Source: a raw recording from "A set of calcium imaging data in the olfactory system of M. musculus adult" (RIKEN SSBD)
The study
In vivo two-photon GCaMP imaging of sensory neuron cell bodies, their axon terminals in olfactory bulb glomeruli, and mitral/tufted cells, comparing activity during nasal airflow and during odors at several dilutions.

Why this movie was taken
It is one trial of a concentration series with butyric acid and 'Hex'. A living, tracheotomized mouse expresses GCaMP3 (brighter when calcium rises) in mitral/tufted cells; that these are dendrites in glomeruli is inferred. Odor: butyric acid 1:300 (from the file label). Artificial sniffing, one cycle per 0.6 s (inferred). Stimulus times are not recorded; odor onset at about 55 s is inferred from other trials; offset is unknown. Both panels show the same 497 x 24 µm strip, about 0.66 µm per displayed pixel. Top: fluorescence in gray. Bottom: dF/F against the mean of 48-53 s, blurred by 4 µm: black no change, red +30%, yellow +80%, white +150% or more, blue -25%, cyan -50%. 208 frames, 0.106 s apart, each the mean of 3 scans, from 48.0 to 69.8 s of a 73 s recording. No motion or bleaching correction, and detector offset not subtracted, so movement or focus shifts can mimic signal changes. No structures are labelled.

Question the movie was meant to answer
Does calcium signal along the strip change around the odor period, and if so where, when and in which direction?

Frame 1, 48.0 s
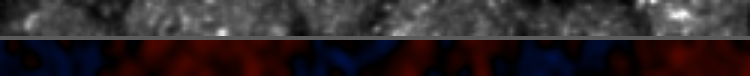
The strip probably crosses several olfactory bulb glomeruli, where mitral and tufted cells spread their apical dendritic tufts to receive input. GCaMP3 shows textured domains, several of them roughly 70-110 µm wide and separated by dimmer gaps, which fits neighbouring glomeruli. Sensory axons carrying one receptor type are known to converge on each glomerulus and release glutamate onto these tufts. Depolarization and spikes then let calcium in, while periglomerular and granule cells, themselves not labelled here, restrain the output. Each glomerulus should therefore report its own receptor's odor preference, shaped by inhibition from its neighbours.

Because the mouse breathes through a tracheotomy, the pump alone moves air through the nose. Sensory neurons can also respond to the airflow itself, so the dendrites may already carry a sniff-locked rhythm. Butyric acid, expected near 55 s, tests which glomeruli add excitation to that background and which are suppressed.

At 48.0 s the dendrites are in their pre-odor state. Calcium is slightly above the baseline mean in some domains and slightly below it in others, with no strong activation. This mild patchwork could be ongoing or airflow-driven activity, but a single frame cannot separate that from noise or small movement. Brighter spots in the raw image may reflect more indicator or tissue rather than more activity.

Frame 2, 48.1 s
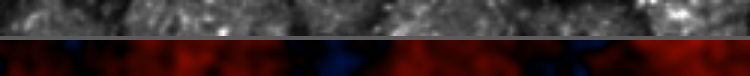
Mitral/tufted tufts in several probable glomeruli carry slightly more calcium than 0.1 s earlier, well before the expected odor. The GCaMP3 rise is modest, still below about +30%, and follows the tissue's domains: it strengthens in the broad second domain, the central one and the one at the bright end of the strip. The domain between the first two stays at or just below baseline, and the dimmer region beside the bright end sits near it.

If real, this could be the rising phase of an airflow cycle, with sensory axons driving some glomeruli more than others. Local inhibition or weak airflow input could keep the quiet domain low. The bright spots hold their positions, which argues against a large sideways shift, but a small focus change or noise could still produce this. One step cannot establish a rhythm; repetition every 0.6 s, or about six frames, would support airflow drive.

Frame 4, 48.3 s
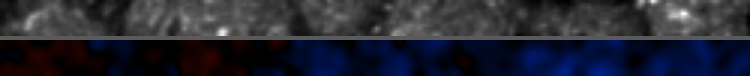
Calcium in the mitral/tufted tufts appears to fall back from the brief rise, and the probable glomeruli do not fall together. The central domain and the one at the bright end weaken first, while the first two domains still hold their elevation; the first even reaches its small peak about 0.1 s after the others. By 48.3 s the central and bright-end domains, and the dimmer region between them, sit slightly below baseline, while the first two keep only patches of faint excess. The domain between the second and central ones stays low throughout.

This could be the falling phase of an airflow cycle: sensory input wanes, inhibition builds and the dendrites clear calcium, with timing that differs between glomeruli. Passing below baseline is expected of any rhythm, since the baseline is its mean. The speed is also plausible, because GCaMP3 is reported to decay with a constant near 150 ms from high calcium (PMC4429559). A small focus change could still contribute. A return of the rise near 48.7 s would favour airflow drive.

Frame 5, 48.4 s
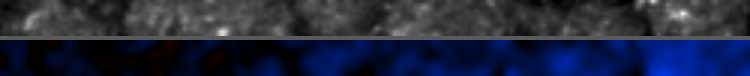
The mitral/tufted tufts keep losing GCaMP3 signal, and the decline now reaches nearly the whole strip. The first two probable glomeruli, last to hold an elevation, drop to about baseline with only small patches of excess. The central domain stays mildly low, near -6%, while the bright-end domain falls furthest, to about -13% on average and near -20% in places.

If this is calcium, the dendrites may be approaching the trough between airflow-driven inputs, as transmitter release wanes and calcium is cleared, with some glomeruli leading others. A value below the baseline mean need not mean active inhibition, because that mean would include the peaks of any rhythm. The deepest trough falls in the domain that also had the highest peak, as expected if that glomerulus simply receives the strongest airflow drive.

The loss also crosses the dimmer tissue between domains, so a slight tilt or focus shift could add to it. Recovery near 48.7 s alone would not settle this, since tissue motion can also be rhythmic.

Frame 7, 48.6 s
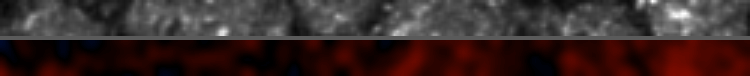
The GCaMP3 signal in the mitral/tufted tufts climbs back above baseline about 0.5 s after the last rise, as expected if each pump cycle drives sensory axons to release glutamate onto them again. The second domain recovers first, the central one returns to about baseline, and the bright-end domain is still clearly low at 48.5 s. By 48.6 s nearly the whole strip is mildly raised, with the bright end highest at about +11%.

The domain between the second and central ones now rises slightly too, which weakens my earlier idea that inhibition or weak input keeps it quiet.

The bright end swings from well below to well above baseline in one 0.1 s step, which fits GCaMP3 brightening quickly when a volley of sensory input arrives together. That the largest rise follows the largest fall fits a glomerulus with stronger airflow drive than its neighbours. The tissue shows no matching sideways shift, but the near-synchronous rise in dim tissue means a rhythmic focus change cannot yet be excluded. One return hints at a cycle, and odor is not yet expected.

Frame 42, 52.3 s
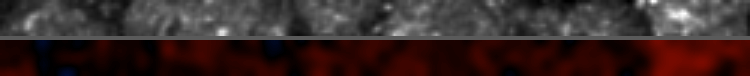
The mitral/tufted tufts remain in the same pre-odor state, with a fast rhythm repeating every 0.6 s, the pump period, and no lasting rise or suppression in any probable glomerulus. Every domain follows it. The swing is largest at the bright end, about 12% either side of its mean, roughly 6% in the central domain and its dim neighbour, and 3-4% elsewhere. At 52.3 s most of the strip is again mildly raised.

This steady recurrence fits airflow repeatedly driving sensory axons, which lock to breathing without added odor in other mice (PMC7378796). The timing differs by glomerulus: the second domain leads the central one by about 0.03 s, the domain between them trails it by about 0.05 s, and the first trails by about 0.1 s. These lags change at the domain borders and stay even within each, as expected if each glomerulus has its own input timing or local inhibition. A uniform focus shift would move all together and a tilt would grade smoothly, so most of this swing is probably calcium. Odor responses must stand out from this cycling background.

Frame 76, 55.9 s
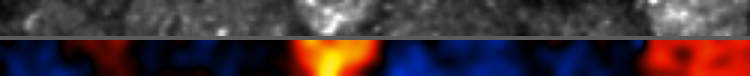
Butyric acid has probably reached the sensory neurons, and two probable glomeruli now respond strongly. The bright-end tufts lead: after sliding about 10% below their usual mean over the last seconds before odor, they rise from 55.0 s and reach about +27% by 55.1 s. The glomerulus between the second and central domains follows about 0.1 s later and is near +40% by 55.3 s. Their sensory axons probably carry receptors sensitive to this acid, and the earlier onset suggests stronger or faster input to the bright end.

The later glomerulus pulses, easing until 55.6 s and climbing to about +80% or more in its core by 55.9 s. The bright-end tufts lose their pulse, hold near +45%, then sag below +30%. These opposite trends, with landmarks in place, argue against a shared focus shift and suggest different input timing, inhibition or adaptation.

The non-responding domains change as well. From 55.0 s the central domain and its dim neighbour sit about 10% below baseline and the first two about 5%, and their next airflow peak almost fails to appear. Such a broad loss of drive fits inhibition recruited by the odor from periglomerular or granule cells, though weakened sensory input remains possible.

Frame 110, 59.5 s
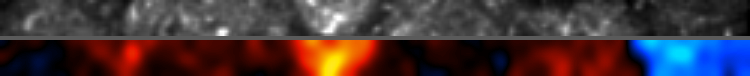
The mitral/tufted tufts in the bright-end glomerulus have switched from excitation to deep suppression, while those in the other early responder remain driven. The bright-end signal falls smoothly, crosses its pre-odor mean at about 56.5 s and reaches -30% by 57.7 s. At 59.5 s it averages about -34%, near -50% in its inner core and -25% at its outer side. Its 0.6 s swing, the strip's largest before odor, is gone while neighbours keep theirs, so that swing was mostly calcium and this glomerulus has probably lost an ongoing airflow drive.

Strong odor may have pushed its sensory neurons into adaptation or depolarization block; sustained periglomerular or presynaptic inhibition could also silence these tufts. The movie cannot separate these.

The other responder pulses every cycle, its average moving between about +25-30% and +55-63%, so its axons still deliver timed input. The central domain stays mostly below baseline, but its cycle is returning and its peaks reach baseline by 59 s. Its dim neighbour recovers sooner, peaking at about +10-17% from 57 s. A compact spot at the border between the first two domains, perhaps a juxtaglomerular cell or dendrite, brightens to about +20% from 57.5 s.

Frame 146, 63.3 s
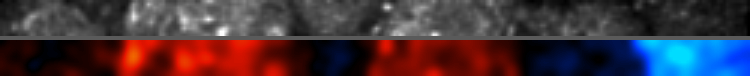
The mitral/tufted population has changed which glomeruli are active: the pulsing odor responder has lost its drive, while the second and central domains have become excited. The responder's last strong pulse comes at about 60.8 s, and its signal falls to baseline by 62.0 s. The central domain, whose peaks had already crept above baseline, steps up at 61.3 s as the responder is still easing, and the second jumps to about +40% at 61.9 s. By 63.3 s both still swell and ease with the airflow, the second between about +15 and +33% and the central between about +6 and +29%.

Butyric acid has probably been turned off or is clearing, ending its direct receptor drive. The two domains may be rebounding as lateral inhibition lifts, or their axons may be responding late. The central domain's early start means its recovery did not wait for the responder to fall silent. Compact spots, perhaps dendrites or small cells, also brighten within both. Focus change is unlikely to be the main cause, because the two flanks gain while the tissue between them falls.

The bright-end tufts remain flat at about -38% on average. If the odor has ended, their suppression outlasts it, suggesting lingering sensory block or adaptation, or persistent inhibition.

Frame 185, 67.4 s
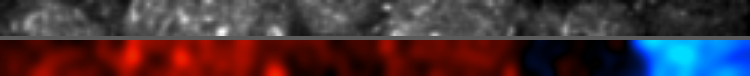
The mitral/tufted tufts are moving partway back toward their airflow-driven state, at different speeds in different probable glomeruli. Central tufts, raised throughout the cycle near 63 s, now fall to about baseline at 67.0 s and climb back to roughly +17% by 67.3 s, so their sustained excitation has faded while the rhythm remains. The second domain does not simply decay: it swells again to about +40% near 65.5 s, with its compact spots brightest, before easing to about +13-26% by 67.3 s. The first domain gains only from about 65.5 s, peaks near +17% at 66.1 s, and reaches its low later than its neighbours, near 67.1 s. The former odor responder pulses weakly around or just above baseline, much as it did before odor, so its axons probably carry only airflow drive again.

This late excitation in the first two domains could reflect late sensory input, slow odor clearance or relief from inhibition. Its separate timing in each makes a shared focus drift a poor explanation, though drift could add to the first's small gain.

The bright-end tufts remain flat near -39% beside neighbours that still cycle. Such local, lasting silence fits blocked or adapted sensory input somewhat better than brief lateral inhibition, but persistent inhibition is still possible.

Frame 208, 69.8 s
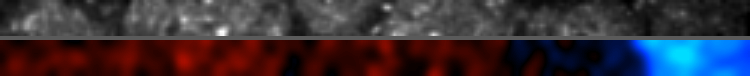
Most mitral/tufted tufts are back to following the airflow, while the bright-end glomerulus stays silenced to the end of the movie. The first and central domains and the former odor responder now fall to or slightly below baseline near 69.4 s and rise again by 69.7 s. The first domain has therefore lost most of its late excess. Only the second keeps one throughout, and it is fading: about +6% at its lows and +14-20% at its peaks, perhaps from slow odor clearance or residual relief from inhibition.

The bright-end tufts hold at about -39% on average, about 12 s after they first fell below -30%, with no pulse while their neighbours cycle. Such selective loss fits sensory neurons that strong acid left adapted or blocked, and so unresponsive to airflow; in another study, glomerular habituation to a long odor was traced to sensory neurons rather than to their synapses (PMC4585128). Lasting inhibition remains possible. Because the detector offset was not subtracted, the true calcium-signal loss may be larger. Movement common to the strip would not spare one glomerulus, so it can explain little of the swing seen here.

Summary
Sensory axons sharing one receptor type are known to excite mitral/tufted tufts within each glomerulus, and local interneurons restrain them. GCaMP3 reports the resulting calcium. From 48 s every probable glomerulus cycled at the 0.6 s pump period, with its own size and lag, consistent with airflow drive; movement probably adds little.

Butyric acid probably arrived at about 55.0 s. The bright-end glomerulus rose first, to nearly +50%. It then fell smoothly through baseline at about 56.5 s, lost its pulse and settled at -34 to -39% until 69.8 s. The glomerulus between the second and central domains followed about 0.1 s later. It pulsed each cycle, averaging up to +63% with +90-100% in its core, weakened after 58 s, and was back at baseline by 62 s.

The other domains dipped and almost lost their rhythm at onset. The dim neighbour recovered by 57 s. The central domain stepped up at 61.3 s and faded. The second jumped at 61.9 s, swelled again near 65.5 s and kept a small excess. Adaptation or block of sensory neurons, and inhibition, probably shaped these differences.

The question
Yes, calcium signal changes around the odor period, in opposite directions in different probable glomeruli. The responder between the second and central domains rises from 55.2 to about 61.5 s (kymograph; 55.9 and 59.5 s). The bright-end domain rises at 55.0 s, then falls far below baseline (59.5, 63.3 and 69.8 s). The second and central domains dip slightly, then rise late (63.3 s).

The movie answers clearly for where, when and in which direction the two largest changes occur. A 1:2700 butyric acid trial on the same strip repeats both, while 'Hex' at 1:300 and 1:8100 produces neither. The answer is partial for the smaller, slower changes: the odor's true timing is unrecorded, focus was not tracked, cell identity is inferred, and calcium in these tufts cannot separate sensory from inhibitory causes.

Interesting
1. The bright-end tufts change from excitation to silence, lasting about 12 s and beyond the likely odor end. The 1:2700 trial shows the same silence, but 'Hex' leaves the pulse intact, and the pulse is present before odor in every trial checked, so permanent damage is unlikely. This could mean depolarization block or adaptation of very sensitive sensory neurons, or persistent inhibition. The fall is certain, the cause is not. Image the sensory axons, test much lower doses, and block GABA receptors.

2. The second and central tufts become excited around the time the neighbouring responder switches off. Simple rebound from that neighbour is doubtful for the second: it also rises late with 'Hex', when the neighbour is never strongly driven, and it rises less at 1:2700, when the neighbour responds equally. Late sensory input or wider inhibition are alternatives. The timing is fairly certain, the cause a guess. Vary odor duration, image axon terminals, and silence periglomerular or granule cells.

3. The responder's rhythm is small but regular before odor, about 3% either side of its mean, and grows to about 15% during it. It also moves from trailing the central domain by about 0.04 s to leading it by about 0.03 s, returning to trailing afterwards. Odor may make its sensory input to each artificial sniff both stronger and earlier. The growth is certain, the shift moderately so, since it is shorter than one frame and smaller at 1:2700. Record pump phase, image faster, and change the pump rate.

